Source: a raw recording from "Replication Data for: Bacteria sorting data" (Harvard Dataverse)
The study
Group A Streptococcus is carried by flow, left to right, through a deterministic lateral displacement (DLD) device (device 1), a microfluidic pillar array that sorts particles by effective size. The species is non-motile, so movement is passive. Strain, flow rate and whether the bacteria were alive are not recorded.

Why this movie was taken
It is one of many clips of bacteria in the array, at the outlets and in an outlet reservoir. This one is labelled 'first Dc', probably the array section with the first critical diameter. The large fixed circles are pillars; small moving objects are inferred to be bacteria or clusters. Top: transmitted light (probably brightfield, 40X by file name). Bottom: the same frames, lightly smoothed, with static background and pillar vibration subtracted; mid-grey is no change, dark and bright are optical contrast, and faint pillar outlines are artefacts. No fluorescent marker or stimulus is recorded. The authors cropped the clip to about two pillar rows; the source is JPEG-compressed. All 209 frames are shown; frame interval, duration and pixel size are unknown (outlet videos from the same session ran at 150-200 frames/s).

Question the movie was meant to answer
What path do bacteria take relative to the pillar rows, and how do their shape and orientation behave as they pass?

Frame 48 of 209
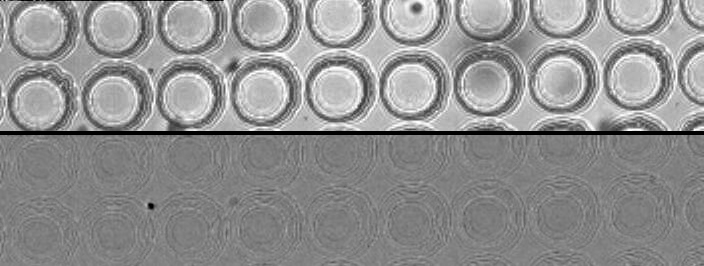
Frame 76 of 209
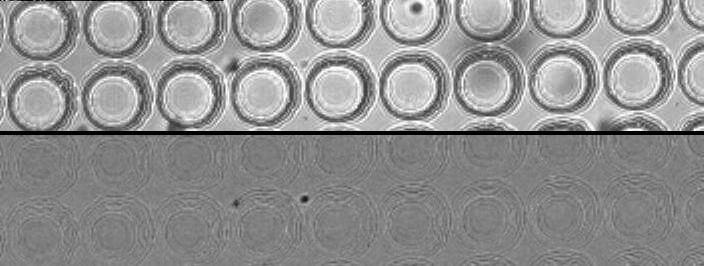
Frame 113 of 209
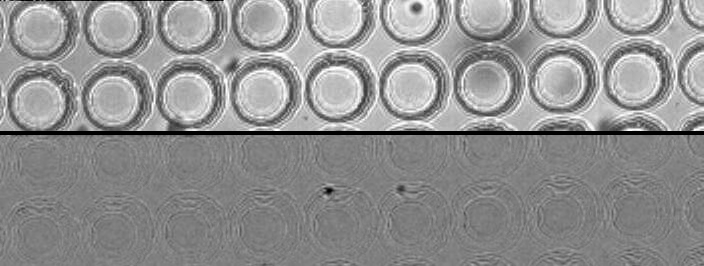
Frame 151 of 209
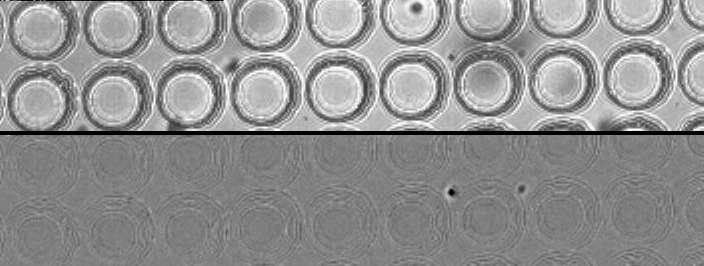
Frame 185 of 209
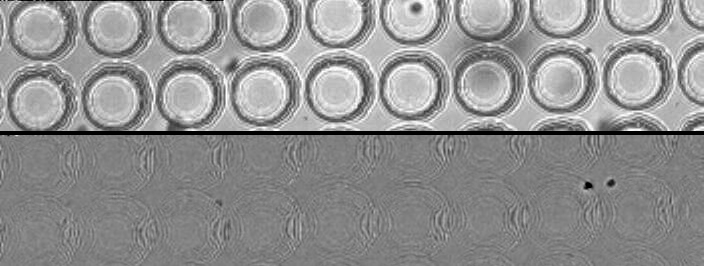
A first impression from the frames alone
Possible zigzag slip by a much fainter body at the opening the dark objects have just crossed. Seen: right after the trailing object's mark, the kymograph shows a weak dark streak. It starts near that object's height and descends toward the row's midline over about 20 frames (roughly 103-125), then fades, with only a hint of it until about frame 145. The sampled line is vertical across the lane, so a body that stays on it this long moves mostly sideways and little downstream. Established: below the critical diameter, particles periodically slip across a tilted row at such openings. Inference: this may be the start of a slip by a smaller or out-of-focus bacterium, on the row and in the period where both dark objects are carried over. It would be a better internal control than the lower-lane body already noted. The crossing itself is not seen, and the contrast is close to the residue.

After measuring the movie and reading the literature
Faint small body slips slowly between sorter pillars
While two dark bacterial objects are carried along the top of a tilted row of pillars, a much fainter out-of-focus body creeps down through the gap between two pillars of that row, which looks like the ordinary route for particles too small to be sorted sideways.

In a deterministic lateral displacement array, objects above a critical size are bumped along a tilted pillar row, and smaller ones periodically slip through it. The first reader saw a weak dark streak in one kymograph and guessed it was the start of such a slip. The pixels support that, with two tests missing: no particle of known size was available, and the clip ends before this body leaves the gap.

Seen: a continuous slow track in the gap at x about 303. Unwrapped around the fourth pillar, it rounds the downstream side from about frame 57 to the last frame while both dark objects rush past. The centre descends from y 74 at frame 68 to 99 at frame 209, passing the row midline near y 91. Over frames 112-209 its path score is 1.76; 100 frame-shuffles reached at most 0.97 and time reversal 1.05. The track survives in the raw panel with a plain 19-frame mean, so neither the authors' subtraction nor my mode removal made it.

Two details change. The body entered near the leading object; the trailing object only hid it. And the dark streak is most simply the upper fringe of a defocused body, 6-9 px above a faint bright centre with a matching band below. That part is less secure: contrast is 1-5 grey levels, the centre is several spots, and in frames 112-145 alone upward paths score nearly as high.

It repeats in 3 of 3 other movies, clearly in two. Slow downward tracks occur in 9 of 64 gaps over four movies; upward ones pass threshold in 3 gaps, all of which hold a stronger downward track. Two of the nine are near threshold. A completed crossing, with the body then carried downstream, was seen once, by eye, in another movie.

Inferred: the row slope of about 0.04 predicts a gap speed of a few per cent of lane speed. This body moves at 5-6%, but other slips span about 3-17%, so the argument explains only that slips are slow.

Untested: size, depth, identity. Bacterium, small cluster or debris are all possible. A similarly faint body stays in the lane past this opening, so faintness does not predict slipping.

Two-mode behaviour is textbook, as in the review PMC7770818, which also reports streptococci sorted by chain length. The source paper could not be found. What is left as new is one filmed example: a sound internal control, not a discovery.

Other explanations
1. Vibration residue, noise or averaging artefact, <3%: frame-shuffles never reach the score (0 of 100), time reversal gives 1.05, and the track survives without mode removal. 2. Subtraction ghost of the trailing object, <2%: it is in the raw panel and precedes that object. 3. More than one faint body contributing to the f103-145 dark streak, about 15%: fixed offset and lower fringe favour one body, but the track is multi-spotted, and a second body enters this gap around f190-209. 4. Body held near pillar, floor or ceiling, about 10% as a contributor: depth is unmeasured, and this is among the slower slips. 5. Return over pillar 5: not seen in the clip, but the exit is not filmed.

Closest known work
Nearest: PMC7770818 (opened, passages), DLD review. Same: particles smaller than the first streamline width follow it and zigzag, larger ones bump; it also reports Beech et al. 2018 separating Streptococcus pneumoniae by chain length (original not opened). Differs: no slow gap transit of a faint bacterium-sized body in the passages read. PMC13118485 (opened, passages): routing probabilities of microspheres and clusters in DLD, gradual transition between modes; cites Akbari et al. 2026, 'Size-based sorting of dynamic bacterial clusters' (not opened, not found in the searches). Same: both modes in one array. Differs: outlet statistics of beads, not single slips. Left as new: only this particular filmed example and its slow speed; not a new mechanism.

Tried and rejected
Contrast stretching of single frames showed nothing of the faint body. Smoothing without handling the vibration left it largely buried. Starting the event at f103 was rejected. Treating the dark streak as a separate body's path was disfavoured by the fixed offset but not excluded. A precise mass-conservation match was dropped after other slips proved up to three times faster. A separate faint dark body at f80-92, y about 67, moves on with the lane, so faintness alone does not predict slipping at a given gap. The short window f112-145 does not settle direction by itself.

